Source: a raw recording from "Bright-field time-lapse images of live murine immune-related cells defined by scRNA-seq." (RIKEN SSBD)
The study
The depositors filmed single live mouse cells in bright field, then isolated each with an automated cell picker and profiled it by single-cell RNA sequencing, which gave its type. One set covers three cell lines (T cell, leukemia, hematopoietic progenitor), apparently imaged as a mixture (inferred from the file name); another covers primary blood CD4+ T, CD8+ T and B cells.

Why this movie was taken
It is one of many recordings in a collection linking label-free images to sequencing-defined cell type, and was not chosen for any event. It shows one cell assigned to the leukemia line. Nikon Ti2-E inverted microscope, 20x objective, greyscale transmitted light, one focal plane; brightness is optical contrast and depends on focus, not a reporter. 30 frames, 1 min apart, 0 to 29 min. The field is a 32 x 32 µm crop, enlarged 4x (bicubic) from 100 x 100 px to 0.08 µm per pixel, with fixed contrast and no averaging or dropped frames. The crop appears re-centred on the cell each frame (inferred), so travel cannot be measured and surrounding objects may shift artificially. No treatment or stimulus is recorded; medium, temperature and substrate are unknown.

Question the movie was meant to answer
What do the shape, outline and internal texture of a single live cell of this type look like over about half an hour, and do they change?

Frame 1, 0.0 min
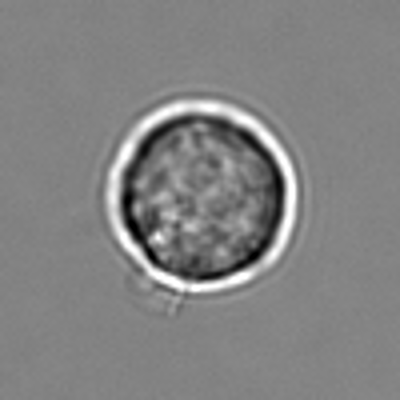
A single mouse leukemia-line cell is resting as a nearly perfect sphere, about 13 µm across, which is the shape expected when actomyosin tension in the cortex and internal pressure balance without strong adhesion to pull the cell flat. In suspension-grown blood cells generally, a large nucleus fills much of the volume. The thin cytoplasm around it holds mitochondria, vesicles and a centrosome, and the cortical actin under the membrane can locally loosen into blebs or polymerise into ruffles and thin lamellae.

The cell looks intact: its edge is sharp and continuous, and its interior is finely mottled, without the shrinkage or large blebs of apoptosis. Refractile granules cluster near one side, probably vesicles or lipid droplets in a cytoplasmic pocket beside an off-centre nucleus, although no nuclear border can be resolved. Just outside that same side sits a faint, thin, folded structure. It may be a membrane veil or ruffle, which would make the cell already polarised, but one frame cannot exclude attached debris. About 50° around the margin from it, a far fainter, blurred streak reaches roughly 4 µm outward; it may be a slender process lying outside the focal plane.

With no stimulus recorded, the movie probes spontaneous behaviour: whether the cortex stays round, whether these outlying structures move as living membrane would, and whether the granules rearrange. Rounding alone does not show mitosis, because these cells are commonly round in interphase.

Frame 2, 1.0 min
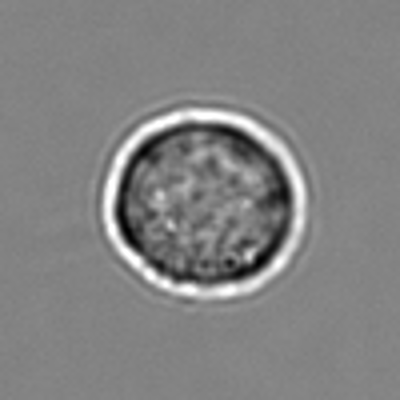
The leukemia cell is remodelling its surface within a minute: the thin folded structure has gone, and the body has relaxed from nearly circular to a slight oval, roughly 14 by 13 µm. Loss that fast fits a ruffle or veil being pulled back as its actin disassembles. The cell margin where it sat is now uneven and beaded, as small residual folds would make it, which modestly favours living membrane. Detached debris, or a fold carried out of the focal plane, remains possible.

The faint streak farther round the margin has not moved from its site and can now be followed 5 µm or more from the cell, so it is probably a slender membrane process, out of focus, attached at one fixed point. The oval probably reflects uneven cortical tension, and no bleb has formed. Inside, the granule cluster has broken up into separate bright points, and a small dark, ringed body, perhaps a vesicle or lipid droplet, now lies near the margin, about 50° around from where the fold was. Cytoplasmic flow and motor transport could do this in a minute, but so could a focus shift or the cell tilting, so individual granules cannot be matched. A spin in the image plane is less likely, because the streak kept its place.

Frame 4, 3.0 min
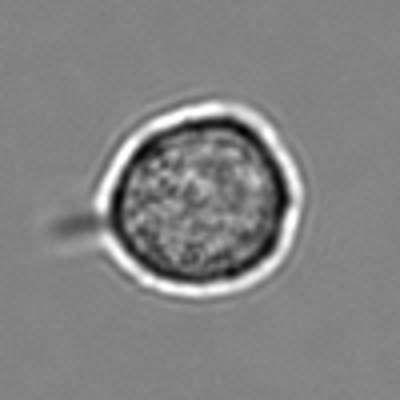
The leukemia cell now has a conspicuous process, and its cortex is losing its even tension. At 2 min a small knob stood on the beaded margin where the fold had been, so that site probably stayed active, or the fold had only dropped out of focus at 1 min. This weakens the idea that it was debris that had detached. By 3 min the knob is gone. Roughly 60° around the cell, the faint streak has darkened into a blurred process reaching 4 to 5 µm beyond the margin, and the outline is drawn toward its base.

The process is probably not a new outgrowth, nor the knob carried around by rolling, because the streak already stood at that spot at 0, 1 and 2 min. More likely a standing process thickened or swung closer to the focal plane. Its narrow form suits a membrane tether, a retraction fibre or an edge-on lamella better than a round bleb, and tension along it could draw out the body. Adherent material is not excluded.

The body has become angular, with a small notch opposite the process, as uneven actomyosin contraction would make it. The bright granule seen at 2 min is no longer visible, which organelle movement or refocusing could explain.

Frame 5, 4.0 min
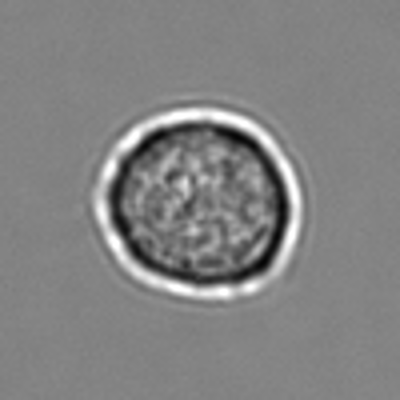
The leukemia cell has lost the bulk of its process from view, but not its attachment: a faint streak remains at the same site, much as before 3 min. The process may have thinned as actin disassembled and membrane was drawn back, or only swung out of the focal plane. The notch opposite has closed and the margin at the process base is continuous. The body is now an oval of about 14.5 by 13 µm. Its flank near the former fold is rather flat and ends in a blunt corner, so cortical tension is still uneven. The cell's section is no smaller than before, which argues against a large loss of volume.

A paired bright and dark streak about 3 µm long now lies just inside the margin, roughly parallel to it and far from the process base. It could be a surface fold seen against the cell, an elongated organelle, or cytoplasm between nucleus and cortex. A bright granule again stands out off-centre, but the whole mottled pattern differs, so refocusing or tilting of the cell could account for both as readily as organelle transport.

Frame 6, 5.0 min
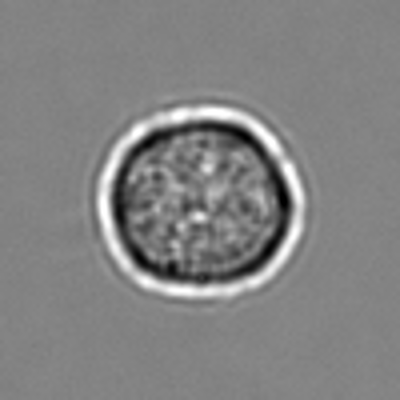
The leukemia cell holds its oval, about 14.5 by 13 µm, but under uneven tension: the flank near the former fold has straightened further between two blunt corners. Stronger actomyosin pull along that stretch, or contact with something below the focal plane, could keep it flat. No bleb or new process has formed. The slender process has not gone, however. Its blurred streak still reaches about 4 µm from the same point on the margin, so the cell keeps at least one fixed attachment or tether while the more obvious ruffling has stopped.

The interior has changed more. The streak beneath the margin is gone, as expected if it was a transient surface fold that flattened, though an elongated organelle could have turned or left focus. Two compact bright granules now stand out, one near the centre. Along the flattened flank lie a compact dark spot, just over 1 µm inside, and a tiny ringed body in the margin itself; the latter resembles the one at 1 min but is not traceable to it. Because the mottling changed throughout while the process kept its place, organelle movement or refocusing explains it better than a spin in the image plane; tilting remains possible.

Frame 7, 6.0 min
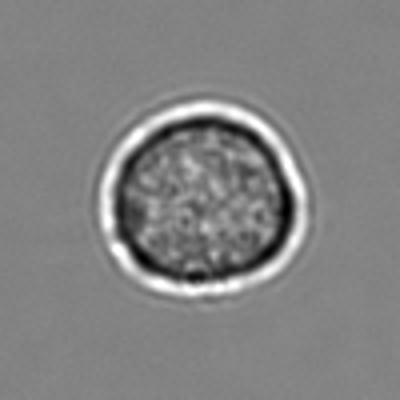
The leukemia cell's cortex stays uneven, with the body about 14.5 by 13.3 µm. The flattened flank persists beside a blunt, gently bulging shoulder, and a small kink marks the margin on the opposite side. Local differences in actomyosin tension could do this, with cytoplasm pushed toward the slacker region. No bleb or new protrusion has formed, and the slender out-of-focus process remains as a faint streak at its old site.

A compact dark body about 1.5 µm wide, capped by a bright arc, now sits at the margin in the flattened flank, close to where the tiny ringed body lay. It may be the same vesicle or lipid droplet at a different focus, or a small surface fold. Both compact bright granules have lost their prominence. A diffuse dark patch has appeared under the cortex near the kink, right at the base of the process; it could be a granule-poor root of cytoplasm or a shallow dent where the process pulls. The mottling has been replaced almost completely within this minute although the process and margin features kept their places, so organelles moved, the focus shifted slightly, or the cell tilted.

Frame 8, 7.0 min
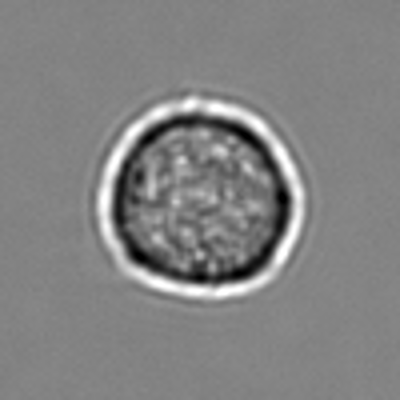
The leukemia cell is still shifting tension around its cortex, with its section now about 14.6 by 13.6 µm. The bulging shoulder has eased into a blunt corner, the kink opposite has smoothed out, and the outline is now faintly polygonal. Local actomyosin contraction and relaxation could do this within a minute. A tiny nub, under about 1 µm, now breaks the margin a quarter turn from the shoulder. It is probably a small surface fold or ruffle tip and is too slight to call a renewed protrusion. The slender process still shows as a faint streak.

The dark body at the margin has lost its bright cap, but the rim remains thickened within about 1 µm of the same place, so a vesicle or lipid droplet passing through focus is as plausible as a transient fold. Above the former diffuse dark patch, a compact dark spot now lies beside a bright streak about 3 µm long, parallel to the cortex. It resembles the streak at 4 min but lies on nearly the opposite side of the cell, so it is more likely a second fold or elongated organelle than the same one returning. The mottling has changed throughout again, while the process has not moved, which disfavours a spin in the image plane.

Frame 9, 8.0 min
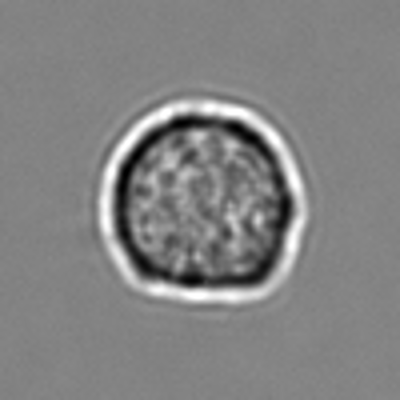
The leukemia cell's cortex is pulling harder and less evenly, so the faintly polygonal outline is now clearly angular. The flank that had been rather flat for several minutes is now straight over roughly 8 to 10 µm between two sharpened corners. On the adjoining side a blunt point stands out, with a shallow dip just beside it. Stretches of stronger actomyosin tension probably flatten the surface and leave slacker corners between them. The section has widened steadily to about 15 by 14 µm, nearly a fifth more area than at 0 min. The cell may be flattening slightly or presenting a wider level to the focal plane; swelling is possible, and shrinkage is not supported. No bleb has formed. The slender process has darkened again close to the margin at its fixed site, while the tiny nub has been absorbed into a smooth margin, as a transient fold would be.

Bright granules now group on the side of the blunt point, and several dark spots about 1 µm wide, perhaps vesicles or other organelles, lie toward the opposite side, while the dark thickening of the rim persists within the straight flank. Cytoplasm may be shifting with the deforming cortex, but refocusing or tilting could produce the same pattern, and one frame does not establish polarity of the interior.

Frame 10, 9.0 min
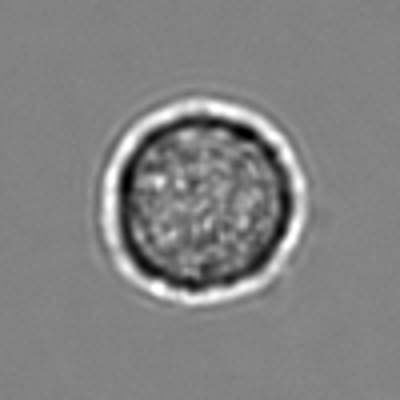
The leukemia cell has let its cortex even out again. The flattened flank has bowed outward, the corner at one of its ends has rounded off and the other has softened, and the dip beside the blunt point has filled, leaving a rounder body about 14.2 µm across. Local actomyosin contraction probably relaxed, letting internal pressure push the surface back toward a sphere. In suspended fibroblasts, shape fluctuates irregularly over minutes and myosin II inhibition stops the contractions (PMC4275901), so recovery within a minute is plausible. Tilting of the cell could also have turned the flat face out of profile.

Small irregularities remain along the formerly flat flank, probably shallow membrane folds, and the slender process is now only barely detectable at its site. No bleb has formed.

The side-to-side contrast inside the cell has not lasted. Most of the larger dark spots are no longer distinct, the mottling is finer, and two bright granules now stand out on the side opposite the earlier bright group. This weakens the case for stable polarity of the organelles, although refocusing could still explain the rearrangement.

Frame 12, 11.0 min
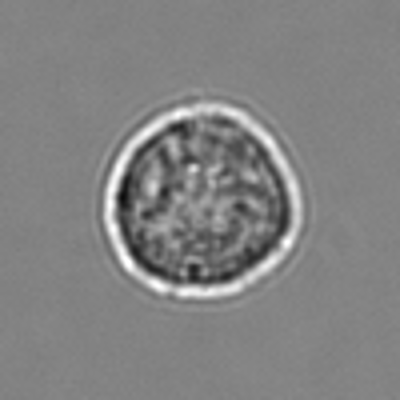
The leukemia cell has entered another spell of uneven cortical tension. Corners and flats had returned along the formerly flat flank by 10 min, and by 11 min the body is a rounded triangle, with two straightened flanks and a blunt corner on one side. This resembles the angular shape at 8 min, so actomyosin contraction probably waxes and wanes over a few minutes. No bleb has formed. A faint out-of-focus shadow lies just outside the blunt corner at 10 and 11 min, so a little membrane may extend there, while the slender process on the opposite flank has nearly faded.

The section has narrowed from about 14.2 to 13.6 µm since 9 min. The dark rim weakened over the same minutes while its inner border hardly moved, so a focus change explains much of this and no real shrinkage need be inferred.

A dark body about 1 µm wide lies just inside the same stretch of margin that was darkened since 6 min, and now has a bright surround. It is probably a vesicle or lipid droplet, though a small surface pit could look alike. Its persistence argues against much rolling. Elsewhere, elongated streaks appeared at 10 min and gave way to patches and one bright granule. Organelles may be moving, but the focus change could also alter this texture.

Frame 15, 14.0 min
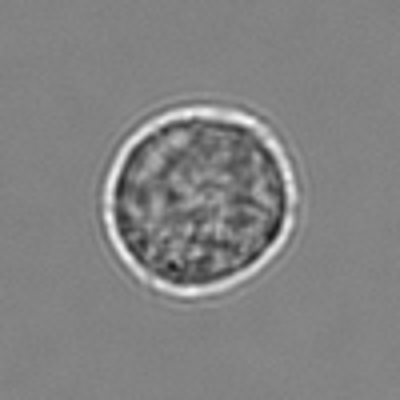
The leukemia cell has relaxed from its latest uneven contraction into a rounder body, about 13.5 µm across. At 12 min the blunt corner had shifted roughly 15 to 20° around the margin, while the dark body moved only slightly, and in the opposite sense. That argues against simple in-plane rolling and suggests the pattern of actomyosin tension itself moved. By 13 min the corner had largely rounded off. At 14 min one flank remains slightly flattened, and no bleb or process has formed. The slender process of the first ten minutes is no longer detectable from 12 min; because the rim has also become fainter, it may have left focus and need not have been withdrawn.

The dark body hugged the margin until 12 min, lay about 1.5 µm inside it with a bright ring at 13 min, and has probably since shifted about 1 µm sideways. This favours a vesicle or lipid droplet over a marginal pit. Motor transport or cytoplasmic flow could move it so far, as could slight rolling. A faint ring about 2.5 µm wide, seen across the cell at 13 min, is gone. It may have been a vacuole passing through focus, and focus may also explain the changing mottling.

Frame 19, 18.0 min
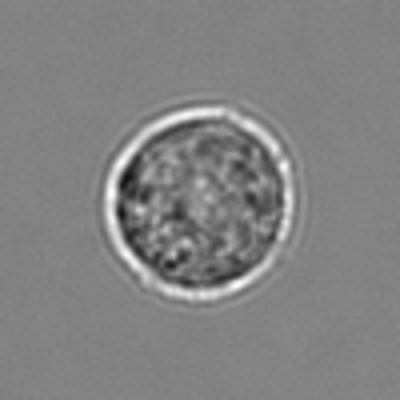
The leukemia cell has gone through another round of cortical tightening and release at an almost constant size, about 13.3 µm across. It was nearly round at 15 min. One flank then began to flatten at 16 min, and by 17 min it ran straight into a blunt corner, with a small break in the margin at its other end. At 18 min the flank has bowed out again. This supports actomyosin tension waxing and waning over a few minutes. Small kinks and points now dot the margin, probably slight membrane folds, and one of them lies where the break was. No process or bleb has formed.

The dark body has stayed within about 1 µm of one place throughout, which argues against whole-cell rolling in these minutes. The mottling also turns over less completely than in the first ten minutes, and part of it can be matched from one minute to the next. What does change is better explained by organelles moving or passing through focus. The body's varying sharpness fits a vesicle or lipid droplet drifting slightly in depth. Dark patches under the former corner persist after it rounds off, perhaps organelle-rich cytoplasm, though their identity is unclear.

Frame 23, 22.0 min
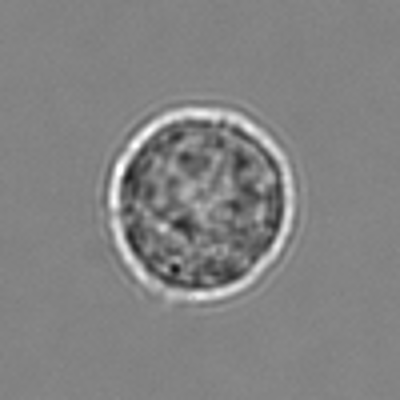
The leukemia cell keeps its size, about 13.3 µm across, through a milder round of uneven cortical tension. One kink in the margin lasted from 18 min, close to the break seen at 17 min, and had become a small notch by 20 min, with the neighbouring flank slightly flattened. By 21 min the notch had closed and the body was rounder. The fold probably opened out as local actomyosin tension eased. At 22 min shallow flats return, and a faint wisp sits just outside the margin near the dark body, perhaps a small ruffle or out-of-focus membrane. No bleb or long process has formed.

The dark, ringed body stayed near the margin until 20 min, appeared about 1.4 µm deeper and a little to one side at 21 min, and was back by 22 min. If it is one object, the excursion of nearly 2 µm suggests a vesicle or lipid droplet moved by motors or cytoplasmic flow. Two granules alternating in focus could look the same. A separate dark patch nearer the centre persists from 21 to 22 min, which argues against complete reshuffling of the interior.

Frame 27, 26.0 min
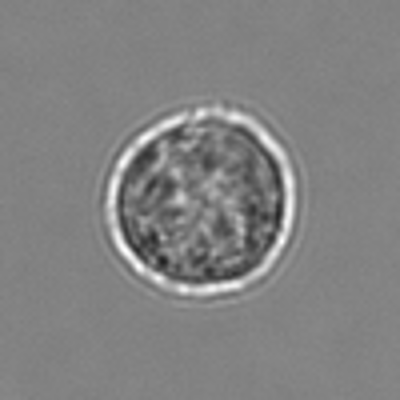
The leukemia cell has released and then rebuilt uneven cortical tension, still about 13.3 µm across. The faint wisp beside the dark body had become a small step in the margin by 23 min and was gone by 24 min, when the body was rounder. That sequence fits a minor ruffle or fold being drawn back into the surface. By 25 min two roughly opposite flanks had flattened; at 26 min one remains straight, and a beaded break interrupts the margin near its end. This is nearly the same flank that straightened at 16 to 17 min, and the break lies close to the earlier one, so this part of the cortex may be repeatedly contractile. Actomyosin probably tightened along the flank and wrinkled slack membrane at its end. No bleb or long process has formed.

The dark body has stayed near the margin, creeping only about 1 µm along it, as a vesicle or lipid droplet loosely held in cortical cytoplasm might. A bright granule off-centre also holds its place from 24 to 26 min, so some organelles persist through the shape change. Short streaks now parallel the straight flank, perhaps elongated organelles or surface folds; a focus shift could also reveal them.

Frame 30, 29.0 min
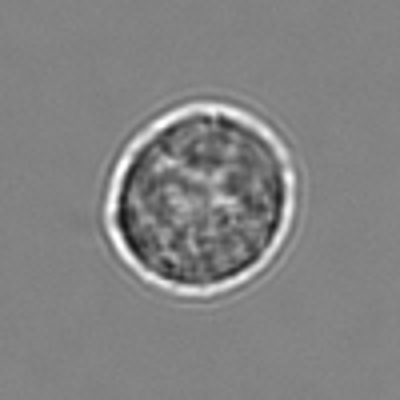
The leukemia cell has eased and then rebuilt uneven cortical tension once more, still about 13.3 µm across. The margin beside the straight flank was still beaded at 27 min, but by 28 min it was smooth and the body nearly round. At 29 min nearly the same flank is straight again, ending in a blunt corner, and a narrow notch indents the formerly beaded stretch. Actomyosin probably tightens repeatedly along this flank and folds slack membrane at its end. With similar episodes at 17 and 26 min, a stable local weakness is likelier, though not proved.

The blunt corner points to the site of the early slender process, and at 28 and 29 min a short, blurred shadow reappears just outside it. The process may have re-formed or come back toward focus, with its pull helping to shape the corner.

The dark body stays within about 0.7 µm, which argues against much rolling. A ring about 2.3 µm wide, seen only at 27 min, was probably a vacuole passing through focus. The bright granule at 26 min cannot be followed.

Over the half hour the cell's cortex fluctuated around a sphere, with early short-lived folds and a slender process at one fixed site, but no visible elongation into a migrating shape, division, marked shrinkage or apoptotic blebbing.

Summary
This leukemia-line cell stays near-spherical, probably because cortical actomyosin tension balances internal pressure without strong adhesion. Local changes in that balance would flatten, dent or round the surface. Its section widened from about 13.2 µm at 0 min to 14.4 µm at 8 min, fell to 13.4 µm by 12 min and then held at 13.2 to 13.5 µm. Much of the fall came with a focus change.

A thin folded structure at 0 min was gone at 1 min, and a knob stood near its place at 2 min. About 50 to 60° away, a slender process persisted at one fixed site from 0 to about 9 min as a faint blurred streak, conspicuous only at 3 min, when it reached 4 to 5 µm and the body was drawn toward it. A short shadow returned there at 28 and 29 min. It could be a membrane tether, retraction fibre or edge-on lamella; adherent material is not excluded.

One flank stayed rather flat from 4 min, was straightest at 8 and relaxed at 9. The cell was angular at 10 to 11, rounder by 13 to 14, roundest at 15, straight-flanked at 17, rounder at 18, straight-flanked at 26, round at 28 and straight-flanked again at 29.

Inside, the mottling turned over almost completely each minute for ten minutes and more slowly afterwards. A dark body, probably a vesicle or lipid droplet, kept close to one stretch of margin from 9 to 29 min, and perhaps from 6 min, apart from brief inward excursions.

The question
The movie answers the question partly. The cell's shape and outline are shown clearly: it is a compact, intact, non-spreading sphere that changes within minutes between round (0, 15, 18 and 28 min) and angular (8, 10 to 11, 17 and 29 min). It shows no visible division, marked shrinkage or apoptotic blebbing. The fixed process site hints at a weak, lasting asymmetry.

Its texture is finely mottled with bright granules and dark bodies, and it also changes. How much is organelle movement remains unclear, because the rim shows that focus shifted between about 9 and 13 min. A spin in the image plane is unlikely, since the process and dark body kept their places; tilting is not excluded. No nuclear border resolves. One cell cannot show what is typical: of three other cells of this line, two stayed near-round, but one, from the same plate number, stayed elongated, ruffling at one end and usually trailing a blurred strand from the other.

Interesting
1. The cell's cortex flattens and recovers irregularly, and one flank straightens at 17, 26 and 29 min, with a margin break or notch at its end. Suspended fibroblasts show irregular shape changes over minutes that need myosin II (PMC4275901), so spontaneous actomyosin contraction is plausible here. I am confident of the shape changes but only moderately of the cause. No regular period is established, and pulses of 60 to 200 s, known in other cells (PMC8982894), would be poorly sampled at one frame per minute. Fast 3D imaging with a myosin reporter, plus ROCK or myosin inhibition, would test it.

2. The dark body remains near one margin for at least 20 min while its surroundings change, so cortical cytoplasm may loosely tether it. Persistence is fairly secure, but identity is uncertain, and the excursions at 13 and 21 min may be two granules alternating in focus. Lipid and lysosome dyes, z-stacks and nocodazole would separate these explanations.

3. The slender process keeps one site for about nine minutes while ruffling stops after 2 to 3 min. It could be a tether to the dish or a rudimentary tail like the strand in the elongated cell. Persistence is secure, identity is not, and its later absence may be focus. A membrane dye with z-stacks, an actin reporter and a non-adhesive surface would distinguish them.

